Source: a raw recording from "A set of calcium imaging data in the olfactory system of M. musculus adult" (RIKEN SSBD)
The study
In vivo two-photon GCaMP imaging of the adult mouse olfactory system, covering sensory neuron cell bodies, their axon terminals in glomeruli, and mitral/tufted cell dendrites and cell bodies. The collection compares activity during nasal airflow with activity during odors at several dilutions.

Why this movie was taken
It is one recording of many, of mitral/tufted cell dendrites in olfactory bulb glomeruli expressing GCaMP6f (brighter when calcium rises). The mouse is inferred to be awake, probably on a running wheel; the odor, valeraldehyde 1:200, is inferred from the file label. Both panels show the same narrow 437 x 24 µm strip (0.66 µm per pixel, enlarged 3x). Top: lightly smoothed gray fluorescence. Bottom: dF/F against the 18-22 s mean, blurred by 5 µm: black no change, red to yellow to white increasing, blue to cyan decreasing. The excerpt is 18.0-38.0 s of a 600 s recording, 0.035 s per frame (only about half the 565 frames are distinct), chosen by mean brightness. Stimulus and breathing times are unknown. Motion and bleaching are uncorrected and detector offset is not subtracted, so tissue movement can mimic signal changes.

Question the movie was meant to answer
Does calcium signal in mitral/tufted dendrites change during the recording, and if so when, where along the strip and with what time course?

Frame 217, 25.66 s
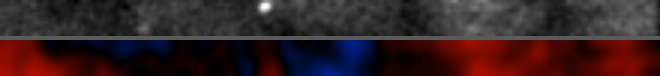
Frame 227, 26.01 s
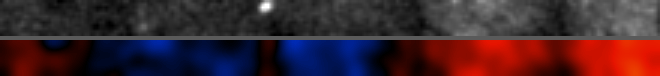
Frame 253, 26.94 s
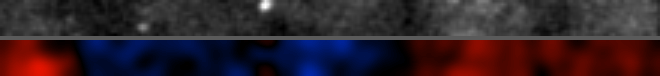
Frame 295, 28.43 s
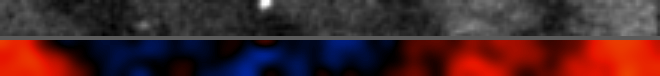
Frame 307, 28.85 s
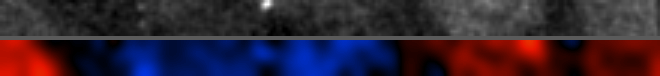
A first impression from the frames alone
Volley-driven tufts fall below baseline for seconds while the spared territory becomes active. Frames: tufts around the spot rise about 70-85% at 25.23 s, then sit at or below their mean until about 35.3 s. The dendrites between the last two gaps barely respond to the volley but rise from about 25.55 s and stay active for seconds. Knowledge: odors can excite some mitral/tufted glomeruli and suppress others in one field in awake mice [PMC11908152]. Inference: a broad first volley may recruit periglomerular and short-axon inhibition that then selects which glomeruli stay active. Loss of breath-linked drive or slow displacement could contribute, and the early volley-to-low transition precedes the visible slide.

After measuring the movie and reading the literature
Smell centres flash, then two go quiet
In one event in one mouse smell-brain recording, four of five neighbouring patches flash together, then two of those four sit slightly dimmer and steadier than before for up to ten seconds while the others do not; the cause was not tested.

What cannot be tested comes first: this is one event in one excerpt, without stimulus or breathing trace, focus reference, sensory-input channel or second movie. The cause of the pattern is therefore open.

The strip holds five territories of mitral/tufted dendrites, probably glomeruli: A at the left end, B and C either side of the bright spot, then D and E. At 25.16-25.30 s four of five brighten together by 78 to 103%; D shows no clear step. Two of those four then go low. C is below its earlier mean in every frame from 25.6 to 35.2 s and B in 97%, against about half before. But only C is low at once (-5.6%); B is at baseline (+0.1%) until about 26.2 s and reaches -9% only after 28.8 s. The sign for C survives four choices of baseline. At about 35.3 s both rise, C to about +41%. Fast fluctuation falls in B and C below its earlier range and holds in D and E, but it also falls in A early on and in the gap between A and B.

Could movement have made this? The field slides about 2 um from 26.2 s, after C has dropped but as B begins to. Frames with the spot in the same place read about -10% before and +10% after 35.3 s, and a simulated slide reproduces little of the change. Yet B, C, D and E step down together at a jerk at 28.8-28.9 s, and another jerk at 34.8-34.9 s precedes the recovery by about 0.4 s. Focus may have deepened the low state. Blurring, the clipped gray panel and the short baseline affect sizes; selection of the brightest moment explains why a volley is present.

The first reader's mechanism is not shown. D was already up before the volley, and A and E took equal or larger volleys yet stayed bright, A to the end and E until about 28.7 s. Volley size does not predict the later level.

The likeliest reading is ordinary territory-specific odor coding over about ten seconds, with odor timing inferred. The nearest paper opened, PMC8059884, reports suppressed and biphasic mitral/tufted responses and finds suppressed calcium nearly always with suppressed glutamate; interglomerular inhibition remains an alternative, and awake responses need sniffing to interpret. Nothing beyond this one sequence is left as new. Repeats with respiration, a calcium-insensitive reference and sensory-terminal imaging would decide.

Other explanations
Rivals 1 and 2 are causes within the best reading and may combine; 3-5 are alternatives to it.
1. Volley recruits periglomerular/short-axon inhibition that selects winners (first reader). For: order in time; lateral inhibition follows early excitation in PMC12236928. Against: only 2 of 4 volleyed territories go low; A and E had equal or larger volleys; D was active beforehand. Sole cause about 10%; inhibition contributing about 50%. Needs silencing; not run.
2. Reduced sensory or glutamatergic drive (receptor-level suppression, adaptation, odor replacing airflow drive). For: fluctuation falls with the mean in B and C; PMC8059884 finds suppressive M/T calcium nearly always with suppressed glutamate. Against: B and C were strongly excited at onset; fluctuation also falls in A, whose mean rises. Main cause about 40%. Needs sensory-terminal or glutamate imaging; not run.
3. Breathing or brain-state change without odor. For: no respiration or stimulus trace; a sniff bout could give the volley; movement near the end. Against: opposite signs in neighbours, D and E keep fluctuation. About 20%.
4. Motion or focus. For: slide, both jerks, shared step-down. Against: C low before the slide, recovery at unchanged lateral position, A rises. Whole effect about 10%; contributing to the deepening after 28.8 s about 60%, and to B's low state about 50%.
5. Bleaching or display clipping. Against: abrupt recovery; present in the unclipped panel. Under 2%.

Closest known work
Nearest: PMC8059884 (opened, passages and a long section), glutamate and M/T calcium in the same glomeruli, anesthetized and awake. Same: suppressed and biphasic responses; suppressive components in 21% of awake calcium glomerulus-odor pairs; reduced inhalation coupling at higher concentration. Differs: suppression almost always accompanied by reduced glutamate; suppressive calcium rare where glutamate was excitatory. Left as new: only this one-trial sequence, a joint volley followed by different states in neighbouring territories; no new principle.
PMC11908152 (opened in passages): excited and suppressed M/T glomeruli in one field in awake mice, suppression scaling with excitation. Differs: concentration study using window amplitudes.
PMC12236928 (opened in passages): early excitability window then odor-evoked inhibition in M/T cells. Differs: measured over roughly 180 ms within a sniff.
PMC3578271 (opened in passages): juxtaglomerular inhibited and OFF responses; 4 of 7 inhibited cells rebounded. Differs: interneurons.
PMC3610170 (opened in passages): awake M/T glomeruli vary with sniffing; sniff bursts can give apparent onset and offset responses. Differs: not this sequence.
PMC7335155 (opened in passages): sensory-neuron antagonism, inhibitory responses noted. PMC8275716 and PMC8127944 (opened in passages): inhibitory M/T calcium; plume responses with rebound noted. PMC13116878 (opened in passages): basal activity as a substrate for inhibited glomeruli.

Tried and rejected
Lateral motion as the whole cause: not supported for C; for B it cannot be separated at onset. Volley size setting suppression: not supported. D recruited only after the volley: rejected. Baseline choice: four baselines keep the sign for C; early B is at or just below zero. Fluctuation loss unique to B and C: rejected, A and a gap fall too. Subtracting the gap between C and D as a common signal gives B -6% and C -12% early, but that gap carries neighbours' signal, so I do not rely on it. Repeated frames: one near-duplicate pair. Breathing frequency: no reliable shared peak, so the lost fluctuation is not called breath-linked. Bright-spot intensity as a focus control: saturated.

